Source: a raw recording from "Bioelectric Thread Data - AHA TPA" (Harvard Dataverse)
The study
Bioelectric threads are fibrin threads seeded with human iPSC-derived cardiomyocytes (WTC-GCaMP6f line), meant to carry excitation between pieces of heart tissue. Here threads were stitched as sutures into an isolated, perfused healthy rat heart.

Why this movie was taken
It is one of repeated trials on a single heart that received three sutures in turn, made to test delivery by suturing. Suture 1 is in place; the left ventricle is filmed and the trigger channel has no stimuli. Four panels show one field: raw grey at left, change at right (black-purple-orange-pale yellow), camera order inferred. Dyes: di-4-ANEPPS and RH237. Top: long-wavelength camera, -dF/F 0-2.5%, bright = depolarised, much affected by motion. Bottom: green camera, dF/F 0-2.6%, which also picks up heart voltage from di-4-ANEPPS, so heart-wide brightening is not calcium; GCaMP6f calcium can come only from the human cells. Whole recording, 0-2.04 s, 409 frames of 5 ms (averaged from 1 ms). Change is against a running baseline (0.4 s top, 1.2 s bottom), lightly smoothed, damped in dim areas. Motion is uncorrected, so edge or texture flicker can be movement, and glow beside tissue scattered light. Scale and use of a contraction blocker are unrecorded.

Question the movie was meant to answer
Without pacing, what signal changes, if any, appear in the heart and along the suture, where and when, and can they be told from motion?

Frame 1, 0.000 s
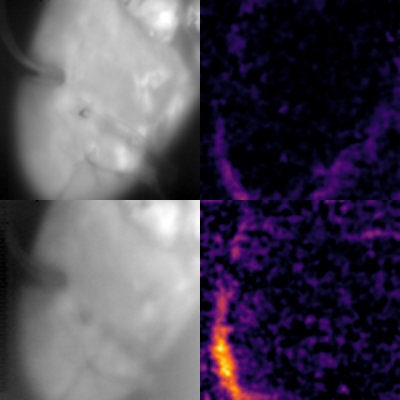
This is an isolated rat heart, kept alive by perfusion through its own coronary arteries, with one fibrin suture carrying human iPSC-derived cardiomyocytes stitched into the left ventricle. Normally the sinus node, or a slower backup pacemaker, starts each beat. Sodium current then depolarises the ventricular myocytes, gap junctions pass the excitation from cell to cell across the wall within roughly ten milliseconds in rat, and calcium release makes the muscle contract. The membrane dyes report that voltage in both cameras, whereas GCaMP6f could report calcium only from the human cells. With no stimuli, the recording asks whether the heart fires by itself and whether the grafted cells show any activity, either following the host or on their own.

At this moment the ventricle is most likely at rest between beats: its broad surface is near baseline in both channels, with only scattered noise. The strongest change hugs the ventricle's outer border, especially in the green channel, and probably reflects the wall sitting slightly off its average position, since excitation should involve the muscle inside the border too. The dark, blunt curved probe pressed against the outer wall is probably the idle pacing electrode: in a paced recording of this heart from before suturing, excitation starts around the tip of a similar probe. The epicardial pit, and the groove running from it to strands that leave the ventricle's lower edge, may mark the stitch; the dark branching lines below look like coronary vessels. No distinct signal follows the groove, so the human cells show no detectable calcium rise yet.

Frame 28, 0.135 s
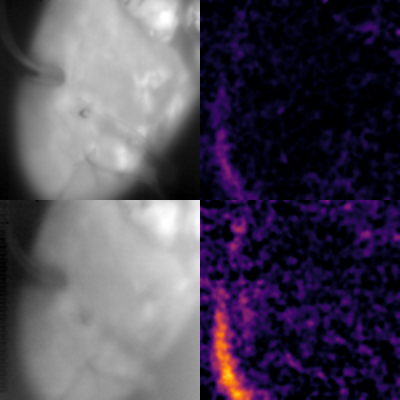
The first sign of spontaneous activity comes from the bright tissue beyond the ventricle's upper margin, probably atrium, which fires on its own. A small patch beside it, at the edge of the field, stirs at 0.100 s; by 0.105 s the main visible mass has brightened in the green camera and more faintly in the voltage camera. It has halved by about 0.115 s and is nearly back to baseline by 0.130 s. A rise within 5 ms that fills the tissue, appears in both cameras and lasts about 25 ms fits the short action potential of rat atrium better than movement. If the edge patch is atrial too, the wave probably enters the visible mass from that side.

The ventricle has not followed: its wall stays at baseline. If this is a conducted sinus beat, the atrioventricular node would be delaying the impulse, in rat typically by some tens of milliseconds. The left border glow has barely changed throughout, which supports a position offset rather than excitation. The stitch region shows no distinct signal, so the human cells give no detectable calcium rise.

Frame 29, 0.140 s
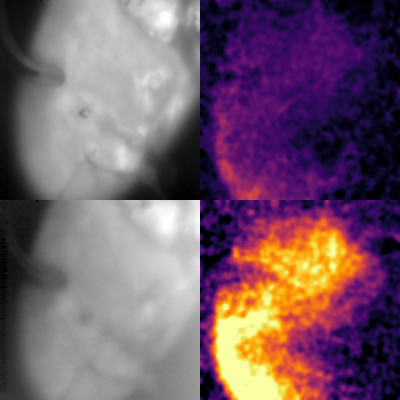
The left ventricle now fires: within one 5 ms frame, depolarisation appears over much of the wall in both cameras, strongly in the green channel and weakly in the voltage channel. The muscle outlines have not visibly shifted, and contraction normally lags the upstroke by several milliseconds, so this is sodium-driven excitation rather than motion. It comes about 35 ms after the visible atrial mass fired, which supports a conducted beat through the atrioventricular node; the PR interval of healthy isolated rat hearts was about 39 ms in other work (PMC6628866).

The outer free wall, the centre and a broad area nearer the base are already some 70-80% of the way up together. The muscle toward the lower right is about 2 ms behind, and the strip of wall at the basal end of the field and the strip along the far border have hardly begun. Such wide, near-simultaneous onset suggests Purkinje fibres delivering the impulse to several inner sites, with breakthrough at the surface, although 5 ms averaging hides the exact order. The outer border's extra brightness probably includes its earlier offset.

No separate signal follows the stitch, so nothing shows the human cells starting or joining this beat.

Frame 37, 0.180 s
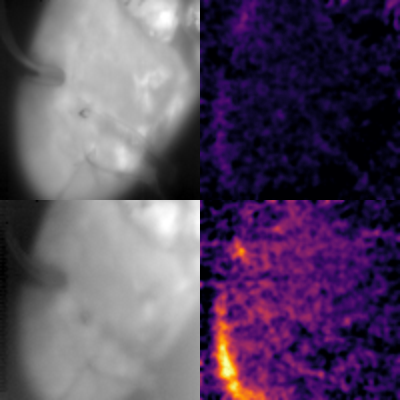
The left ventricle completes its upstroke and then repolarises by about four fifths within 40 ms. At 0.145 s nearly the whole visible wall is depolarised in both cameras; the strip along the border opposite the outer free wall reaches its peak only at 0.150 s, so that muscle activates about 4 ms late. By 0.155 s roughly half of the main signal is gone, and a slower decline leaves about a fifth in the green camera at 0.180 s, while the voltage camera is already near baseline. This fast fall with a tail fits the rat ventricular action potential, in which transient outward potassium current repolarises the cell early, while sodium-calcium exchange, balanced by other potassium currents, shapes the slow tail. The outlines hardly shift, so the wall-wide signal is mainly voltage.

Muscle toward the lower right stays weak throughout, possibly because pale fat or connective tissue covers it. The outer border's glow outlasts the beat, supporting the earlier reading of a position offset, and the small spot left at the upper edge is probably similar.

Human iPSC cardiomyocyte calcium transients typically last hundreds of milliseconds, yet no lingering signal marks the stitch, so the graft shows no detectable response.

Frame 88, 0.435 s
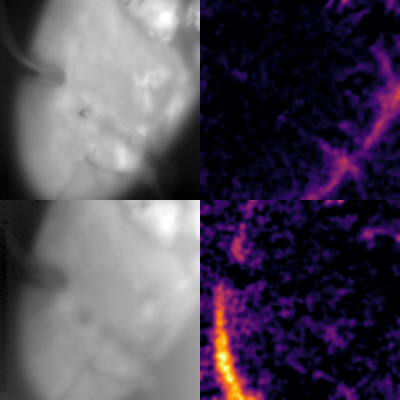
The left ventricle finishes repolarising and then rests electrically while the heart sways slightly. The residual voltage signal leaves the muscle by about 0.220 s, and no second ventricular beat appears by 0.435 s, almost 300 ms after the upstroke. That is slow for an isolated rat heart, which in other work beat about every 200 ms (PMC6628866), so the pacemaker may be slowed.

The voltage camera's outer-border signal peaks near 0.265 s and is gone by 0.390 s, while the green border glow weakens and then recovers: light falls and returns in both cameras, so this is displacement. The opposite border lights up from about 0.350 s. Both borders move the same way at the same time, first toward the far side and then back, by an amount too small to see in the outlines. That is the heart swaying as a whole, perhaps nudged by the beat, rather than two walls closing inward; visible contraction is weak, and a blocker may or may not have been used.

Fine lines near the pale patch follow tissue edges and have no clear green counterpart, so they are probably motion too. The human cells still show no detectable calcium signal.

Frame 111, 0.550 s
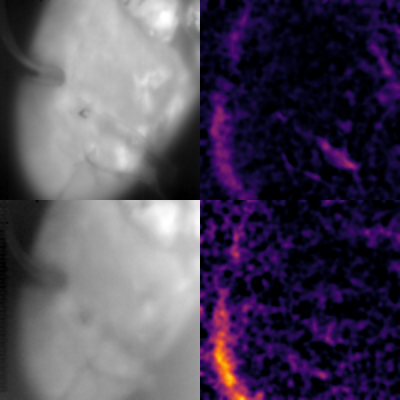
The presumed atrium fires a second time. The patch beside it at the edge of the field stirs at 0.515 s, the visible mass brightens from its near flank at 0.520 s and fills by 0.525 s in the green camera, and it is back to baseline by 0.540-0.550 s, as brief as its first activation. The repeated order, edge patch first and main mass 5-10 ms later, suggests a wave crossing the atrium and strengthens the reading of a spontaneous atrial rhythm. The interval of about 415 ms, some 145 beats per minute, confirms slow pacemaking; cooling, dye or a blocker could contribute.

The left ventricle stays at rest, with no wall-wide depolarisation at 0.550 s. That fits the impulse still being delayed in the atrioventricular node, as the first beat needed about 35 ms.

The heart meanwhile shifts slowly: the voltage camera's lower-right border signal fades as the outer border reappears and the green border glow weakens, with both borders moving in the same direction, so it sways back as a whole. The streak by the pale patch lingers through the atrial event along a tissue edge, so motion remains likelier than activity. The human cells show no distinguishable calcium transient.

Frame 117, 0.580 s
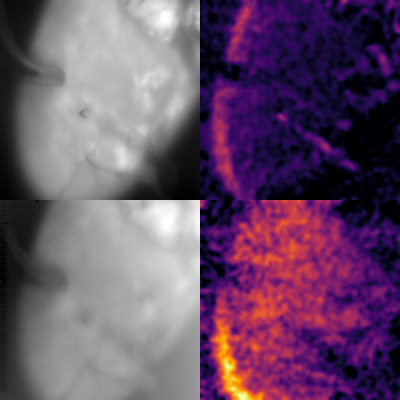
The left ventricle fires its second spontaneous beat, again following the presumed atrium. Depolarisation begins at 0.555 s, about 35 ms after the visible atrial mass fired and 415 ms after the first ventricular onset. The repeated order and constant delay strengthen the case for one-to-one conduction through the atrioventricular node.

The outer free wall, centre and a broad area nearer the base again rise together, while the basal strip at the end of the field follows about 2 ms later and the far-border strip about 3-4 ms later, so the impulse probably entered by the same Purkinje route. Both cameras show the wall-wide peak at 0.560 s while the muscle outlines barely shift, as expected for voltage. The signal drops steeply by 0.570 s, then more slowly; at 0.580 s about a third remains in the green camera and only a weak residue in the voltage camera, repeating the first beat's early repolarisation and tail. Muscle toward the lower right again responds weakly.

A tiny spot beside the epicardial pit persists in the voltage camera without a distinct green counterpart, so edge motion is likelier than graft activity. The human cells show no separable calcium rise.

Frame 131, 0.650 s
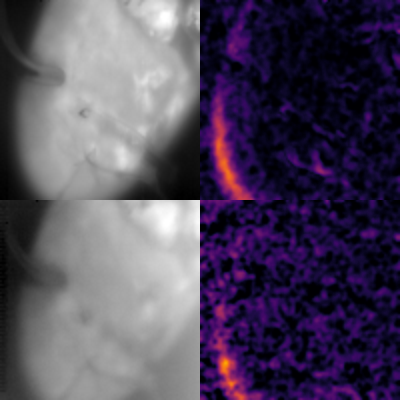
The left ventricle finishes repolarising while the heart begins to shift in the field. The green voltage tail fades smoothly across the wall, is faint by 0.605 s and is lost in noise by about 0.625 s, roughly 70 ms after onset. The uniform decline suggests muscle cells repolarising together through potassium currents, with no re-excitation.

Mechanical change outlasts the voltage, as in the first beat. From 0.625 s the lower outer border strengthens in the voltage camera while its green counterpart weakens, so light falls in both. The pit, the pale patch and the borders all start moving together, mainly toward the base, from about 0.6 s. A shift shared by the whole surface is displacement of the heart rather than the wall drawing in, although a small contraction could be hidden in it. The oblique streak disappears as new curved lines appear along the pale patch's edge, so these are probably motion too.

At 0.650 s the muscle around the pit is at green baseline. A strong human calcium transient started by this beat would probably still be visible, so the graft shows no detectable response.

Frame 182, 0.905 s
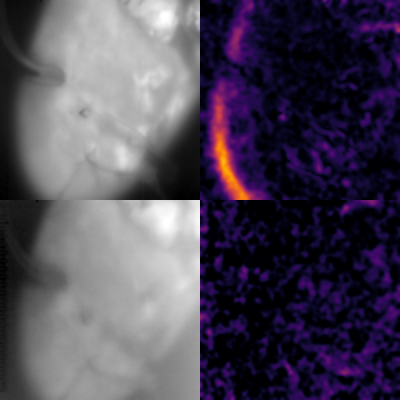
The left ventricle stays in electrical diastole while the heart goes on moving. No wall-wide depolarisation appears in either camera, and the presumed atrium does not fire between beats either. The thin arc beside it at 0.905 s does not fill the tissue, so it is not firing.

Part of the motion repeats the first cycle: the voltage camera's outer-border signal is strong near 0.690 s, about 135 ms after ventricular onset, and fades by 0.735 s, and the opposite border and the junction beyond the pale patch dominate from 0.780 to 0.860 s. Underneath runs a slower shift with no counterpart in the first cycle: since about 0.6 s the whole surface has been creeping toward the base, and from 0.86 s it also swings toward the far side. By 0.905 s the outer border is strong again while its green glow is gone: light falls in both cameras, as displacement would cause. No beat precedes this return, so border signal does not prove contraction; perfusion or movement of the support are likelier causes of the slow part.

The streak between pit and junction follows this swing without a distinct green counterpart, so the human cells show no detectable calcium rise.

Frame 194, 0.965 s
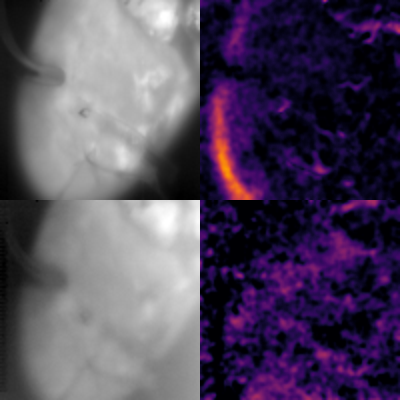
The heart begins its third spontaneous beat, again atrium first. The patch beside the presumed atrium stirs at 0.925 s, the atrium's near flank follows at 0.930 s, and the main visible mass depolarises at 0.935 s, strongly in the green camera and faintly in the voltage camera, before falling quickly through 0.945 s. The left ventricle waits about 35 ms from the atrial half-rise, probably while the impulse crosses the atrioventricular node, then starts to depolarise at 0.965 s. Ventricular onsets are now about 415 and 410 ms apart, so the pacemaker is slow but steady.

The onset frame catches only the first tenth or so of the upstroke, so it looks weak and patchy across the centre, base and lower wall, with a faint haze in the voltage camera, as expected if Purkinje fibres excite several sites. The extreme outer border stays dark in the green camera while the muscle inside it fires, further evidence that its glow reflects position rather than voltage.

A faint green streak runs along the groove between pit and junction before the beat, rising slowly from about 0.8 s. It precedes both atrial and ventricular firing, so the host cannot have triggered it. Raw light rises there equally in both cameras as the heart shifts, whereas voltage would drive them in opposite directions and human calcium should show mainly in the green one, so it is displaced tissue.

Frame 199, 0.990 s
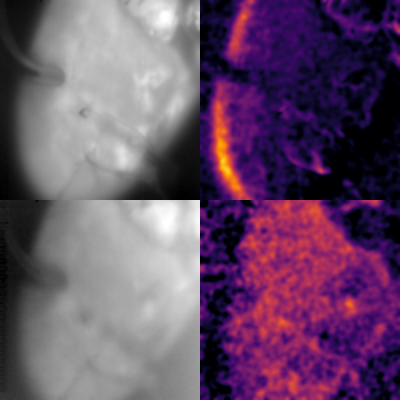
The left ventricle completes its third upstroke and is already well into repolarisation. After the faint onset at 0.965 s, nearly the whole wall depolarises within 5 ms, peaking at 0.970 s in both cameras while the outlines barely shift. Such near-simultaneous excitation again fits Purkinje delivery to many sites. The strip at the basal end of the field and the one along the border opposite the outer free wall reach their peaks only at 0.975 s, as the main wall is already falling. The far-border strip again activates about 4 ms after the main wall, as in the first two beats, probably because it lies furthest from the sites of breakthrough.

The green signal drops steeply to 0.980 s and then more slowly, leaving about a third of the peak at 0.990 s, as in the earlier beats. The voltage camera is nearly back to baseline except at the outer border, where position still contributes.

A small green spot at the pale patch stands above its surroundings. It was already faintly brighter before the ventricle fired, while the heart was shifting, and no matching line follows the stitch, so displaced bright tissue explains it better than graft calcium.

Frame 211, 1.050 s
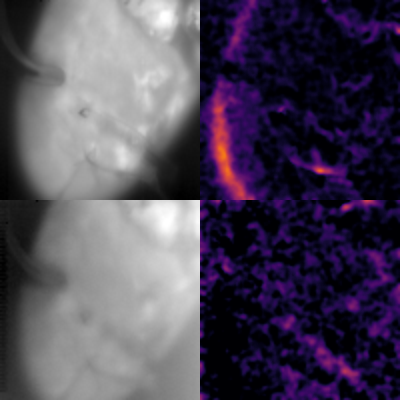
The left ventricle finishes its third repolarisation and returns to electrical rest. The green voltage tail declines smoothly, is faint at 1.020 s and is nearly lost in noise by 1.030 s, about 65 ms after onset, so recovery repeats the earlier beats without re-excitation.

As this host signal clears, an oblique green band is left between the pit and the lower-right junction and remains through 1.050 s. An elongated signal outlasting host voltage is what a GCaMP6f calcium rise in a suture could look like. Yet this is the streak that was already there before the third beat, still growing as the heart shifts toward the base and the far side. Raw light rises along it by the same amount in both cameras, its course follows the movement of the surrounding tissue, and other tissue edges, such as that of the pale patch below, brighten with it. It is therefore displaced groove tissue rather than human calcium.

The spot at the pale patch also persists after the host repolarises, together with the other texture edges, so it too is tissue out of position.

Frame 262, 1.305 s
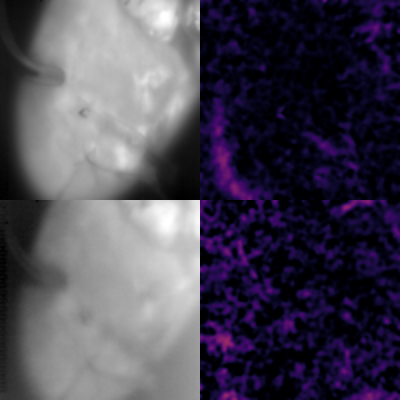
The left ventricle stays in electrical rest while the heart reaches the far point of its slow shift and comes partly back. No wall-wide depolarisation appears, as expected with the next ventricular beat due near 1.375 s. The voltage camera's outer-border signal is strong near 1.090 s, while the green border is dark, so light falls in both cameras. That border has been displaced since about 0.9 s, before the third beat, so the coincidence with 125 ms after ventricular onset does not show contraction on its own. Pit, pale patch and both borders are all furthest toward the base near 1.09 s and then move back together. By 1.180 s the opposite border and the junction beyond the pale patch dominate, and both fade by 1.305 s, as the heart settles.

The oblique green band between pit and junction is strongest around 1.05-1.10 s, exactly when the displacement is greatest, and declines gradually with it through 1.3 s. It has therefore spanned some 400 ms around the third beat, with no step at the beat itself, and tissue movement accounts for nearly all of it. This is motion of the groove; a human calcium transient too weak to stand out from it cannot be excluded.

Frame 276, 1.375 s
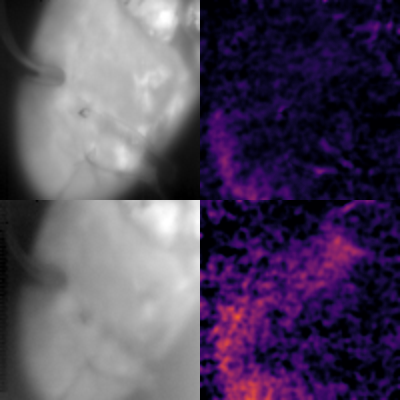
The heart begins its fourth spontaneous beat, atrium first again. The patch beside the presumed atrium stirs at 1.335 s, the atrium brightens mainly along its near flank at 1.340 s, and the main mass fires at 1.345 s, with a faint haze in the voltage camera. By 1.350 s the fading signal is concentrated at its upper part, and by 1.365 s only the edge streak present before firing remains. The same order has preceded every ventricular beat so far, so a wave crossing the atrium over some 10 ms explains it better than movement.

The left ventricle is still at rest at 1.365 s but is depolarising in both cameras by 1.375 s, about 35 ms after the atrial mass at half-rise and about 410 ms after its last onset. The outer free wall and a patch near the base show the earliest rise while the lower right stays near rest, as in the first two beats, which supports a repeatable Purkinje entry.

The suture path gives no green signal linked to onset, so nothing suggests the human cells trigger this beat.

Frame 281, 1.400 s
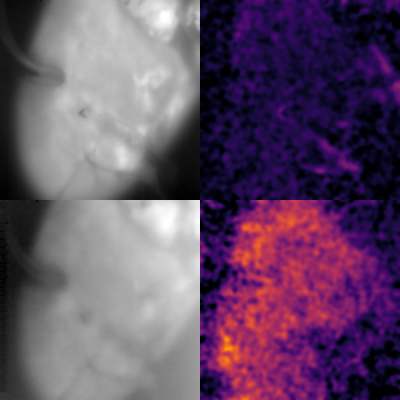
The left ventricle completes its fourth upstroke and is already repolarising. After the patchy onset at 1.375 s, sodium current excites most of the wall within one frame: both cameras peak at 1.380 s while the muscle outlines barely shift. The green signal then falls fastest until 1.390 s and more slowly to a moderate tail at 1.400 s, again fitting early transient outward potassium current followed by a slower phase. Muscle along the border opposite the outer free wall reaches its peak only at 1.385 s, about 4 ms behind the main wall as in every beat so far, so it activates consistently late.

As the voltage camera nears baseline, thin streaks strengthen from 1.390 s along the groove and the far border, probably as a small displacement begins. The groove streaks lack a distinct green counterpart, so they do not indicate graft calcium. A calcium transient started in the human cells by this beat could still develop while the host's green tail fades.

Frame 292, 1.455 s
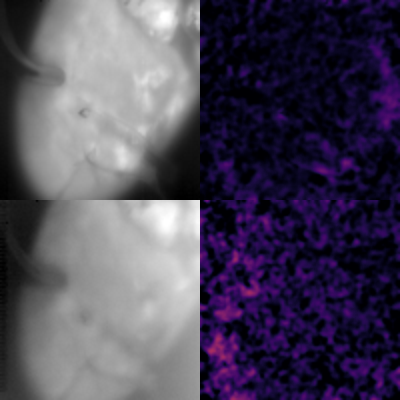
The left ventricle finishes its fourth repolarisation and returns to electrical rest. Its green voltage tail drops quickly to 1.410 s, then fades more slowly and evenly until it is faint at 1.430 s and nearly lost in noise by 1.445 s, about 70 ms after onset. Recovery therefore takes as long as in earlier beats, with no re-excitation. The green glow left along the outer border does not decay with the muscle, which again suggests displacement.

No distinct green band runs from pit to junction at 1.445 or 1.455 s, although host voltage has cleared. The heart has by now settled back from its slow shift, so the band's absence fits its having been displaced tissue around the third beat. The groove instead carries voltage-camera streaks, which persist past host repolarisation and break up by 1.455 s without a green counterpart, probably as tissue edges move slightly. The graft shows no detectable response to this beat, although weak or intermittent firing remains possible.

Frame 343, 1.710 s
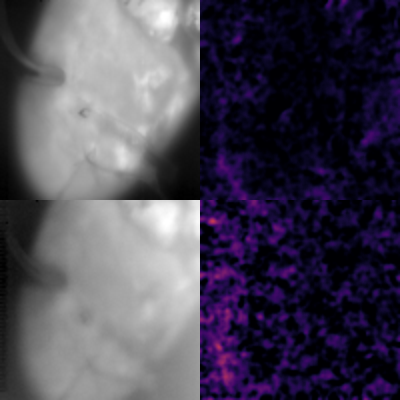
The left ventricle stays in electrical diastole with only small movements of the heart. No wall-wide depolarisation appears in either camera, as expected with the next ventricular beat due near 1.785 s. At 1.500 s, again about 125 ms after ventricular onset, the voltage camera shows signal along the outer and opposite borders and the lower rim between them, while the green outer-border glow weakens. Both edges are moving the same way, slightly toward the base and the far side, so the whole heart shifts rather than the two walls closing inward. The similar lag after most beats suggests each beat gives the heart a small push. By 1.580 s the voltage camera is nearly quiet and the green border has recovered as the heart moves back. Weaker border signals then alternate sides at 1.625 and 1.670 s, so small sway probably continues.

No distinct green band joins the pit to the junction from 1.500 to 1.710 s, long enough to expose even a delayed human calcium transient of ordinary duration and clear strength. Weak or intermittent graft activity cannot be excluded.

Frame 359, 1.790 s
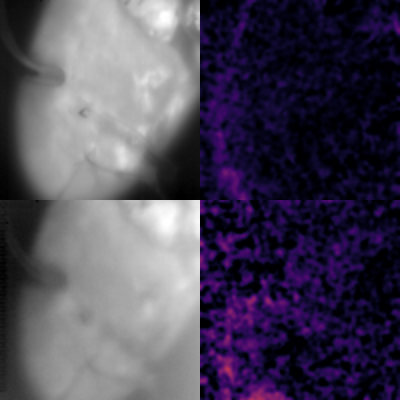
The heart begins its fifth spontaneous beat, and atrial excitation again comes first. In the green camera, a small patch brightens at 1.750 s beyond the ventricle's far margin, next to the presumed atrium, the atrium's near flank follows at 1.755 s, and its main visible mass fires at 1.760 s and is nearly back to baseline by 1.775 s. The same order has preceded every earlier beat, so an excitation wave probably crosses the atrium toward the visible mass in about 10 ms.

The left ventricle is still at rest at 1.775 s and starts to depolarise by 1.790 s, about 35 ms after the atrial mass at half-rise and 415 ms after its last onset. This frame catches less than a tenth of the upstroke, a faint haze over the lower outer wall, the muscle around the pit and the centre. Their lead over other parts is too small to show a different breakthrough.

Border signal crosses from the far side to the outer side before ventricular firing, favouring recoil or sway. No green line precedes onset along the suture, so nothing suggests the graft triggers the beat.

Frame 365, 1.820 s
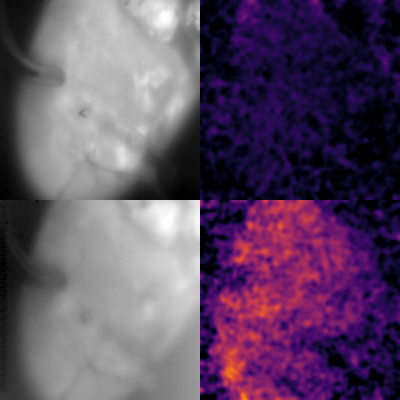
The left ventricle completes its fifth upstroke and is well into repolarisation. Sodium current excites most of the wall within 5 ms of the faint onset, in both cameras and with the muscle outlines barely shifting. The outer wall, the centre and the area nearer the base that rose early before reach half-height together. The strip at the very basal end of the field is weak at 1.795 s and full only at 1.800 s, some 2-3 ms behind, and the strip along the far border follows about 4-5 ms behind. Both lags are much the same as in the earlier beats, so the activation order is stereotyped: the beats look different at onset mainly because the frame boundary falls at a different point of the upstroke.

The green signal falls steeply to 1.805 s, then more slowly to a moderate tail at 1.820 s, while the voltage camera nears baseline, repeating the earlier recovery. A brighter patch beside the pit at 1.805-1.810 s fades with its surroundings, so host voltage explains it better than graft calcium. No line follows the suture, but the tail could still hide a weak human calcium rise.

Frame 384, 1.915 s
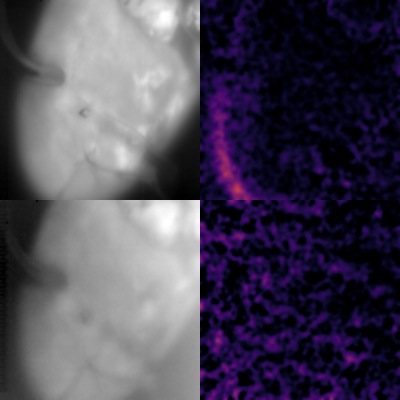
The left ventricle finishes its fifth repolarisation and rests electrically while the heart moves slightly. Its green voltage tail fades evenly across the muscle, is faint by 1.850 s and lost in noise by about 1.870 s, 60-80 ms after onset, with no re-excitation.

The outer border then shows the mechanical phase. Its voltage-camera signal emerges at 1.850 s, just as host voltage disappears, and is strong from 1.885 to 1.915 s, while the green border glow weakens markedly by 1.885 s. Light thus falls in both cameras, at much the usual lag. The far border moves the same way by a smaller amount, so this is mostly sway that the beat probably sets off, with any inward contraction very small. The upper stretch of the outer border fades by 1.915 s while the lower stretch persists, so the movement is uneven along it.

No green band joins the pit to the junction 60-125 ms after onset, so the graft again shows no detectable response. A slower or weaker human calcium rise cannot be excluded.

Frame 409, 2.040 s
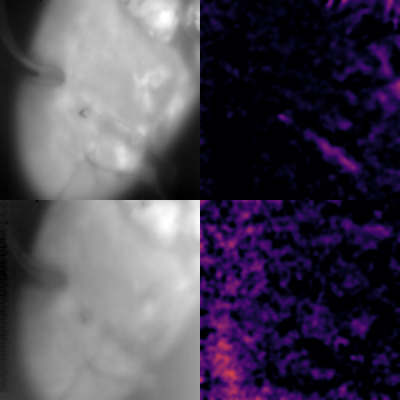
The left ventricle stays in electrical diastole as the heart swings back after the fifth beat. The outer border's voltage-camera signal is nearly gone by 1.955 s while its green glow recovers through 2.040 s, so light rises in both cameras as that border moves outward. The far border then brightens in the voltage camera as it moves the same way. No wall-wide depolarisation appears, and the next ventricular beat, due near 2.20 s, falls after the recording ends.

An oblique voltage-camera streak along the groove between pit and junction emerges at 1.980 s and persists. Graft depolarisation could look like this, but human cells should also raise GCaMP6f calcium, and green light along the groove is instead slightly lower than beside it. Dimming in both cameras means displaced tissue, the reverse of the groove brightening around the third beat.

Overall, the movie shows five spontaneous ventricular beats about 413 ms apart, each about 35 ms after the visible atrial mass fires. Host voltage separates from motion by its fast, wall-wide rise, with light moving in opposite directions in the two cameras, whereas motion changes both alike. Graft activity is not demonstrated, though weak signals could be missed.

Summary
The perfused rat heart drives itself. Tissue beyond the ventricle's margin, presumably atrium, fires at about 0.105, 0.520, 0.930, 1.340 and 1.760 s, each time as a wave that first shows at the edge of the field and reaches the main visible mass 5-10 ms later. The left ventricle follows about 35 ms after that mass at half-rise in every beat, with onsets at 0.140, 0.555, 0.965, 1.375 and 1.790 s, which fits one-to-one conduction through the atrioventricular node. Sodium current then depolarises most of the visible wall almost together, within about 5 ms, probably with Purkinje fibres delivering the impulse to several sites. The strip at the basal end of the field lags by 2-3 ms and the far-border strip by 3-5 ms in all five beats. The green voltage signal halves in about 20 ms, then fades more slowly and is lost about 60-80 ms after onset, as expected from early outward potassium current and a slower tail. Movement is slight. A small whole-heart sway often follows a beat by about 125 ms, and a single slow shift toward the base runs from about 0.6 to 1.1 s and then partly reverses. Clear inward contraction is not shown. The ventricle then waits in diastole for the next beat, about 413 ms after the last. The human cells show no demonstrable activity.

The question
Partly answered. The host's electrical activity is clear: five unpaced ventricular beats rise almost together across the wall in both cameras while the outlines barely shift (peaks at 0.145, 0.560, 0.970, 1.380 and 1.795 s; tail at 0.990 s). They can be told from motion: voltage makes raw light rise in the green camera and fall in the long-wavelength one, whereas movement changes both alike, follows borders and tissue edges, and outlasts voltage (0.265, 0.690, 1.500 s). Along the presumed suture path, voltage-camera streaks (0.550, 2.040 s) lack a matching green rise. The one green band there (clearest 0.905-0.960 and 1.035-1.155 s) began before the third beat, rose equally in both cameras and followed tissue displacement, so it is motion. Averaging 30 beats from two further recordings of this suture also gave no repeatable late green rise along the groove above about 0.1-0.2%. The suture's exact course is uncertain and cells deeper in the wall would be hidden, so weak graft activity is neither shown nor excluded.

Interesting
First, the pacemaker is slow, about 145 beats per minute, yet the atrium-to-ventricle delay stays near 35 ms. Healthy isolated rat hearts elsewhere had beat intervals near 0.196 s and PR intervals near 39 ms (PMC6628866), and in rabbit di-4-ANEPPS slowed the rate lastingly but atrioventricular conduction only briefly (PMC8222999). The dye cannot be the whole story: an unpaced recording of this heart before suturing, also with dye, beat at about 218 per minute. Cooling, time or handling may add to it. The rate is certain, the cause is not. An electrogram with temperature control, before and after suturing, would test it.

Second, ventricular activation is stereotyped. The same regions lead and lag by the same few milliseconds in every beat, whereas in a paced recording before suturing excitation started from one patch around the electrode tip. This favours steady Purkinje delivery undisturbed by the suture, with moderate confidence, because no sinus-rhythm map of this same view exists from before suturing. Mapping at 1 ms before and after stitching would help.

Third, a sub-resolution shift of the heart can imitate a glowing suture. The groove band had the place and shape expected of graft calcium and was exposed only by its early start and equal change in both cameras. Confidence is high that it was motion. Cell-free sutures, motion correction and GCaMP6f imaging without voltage dyes would show what a real graft signal looks like.

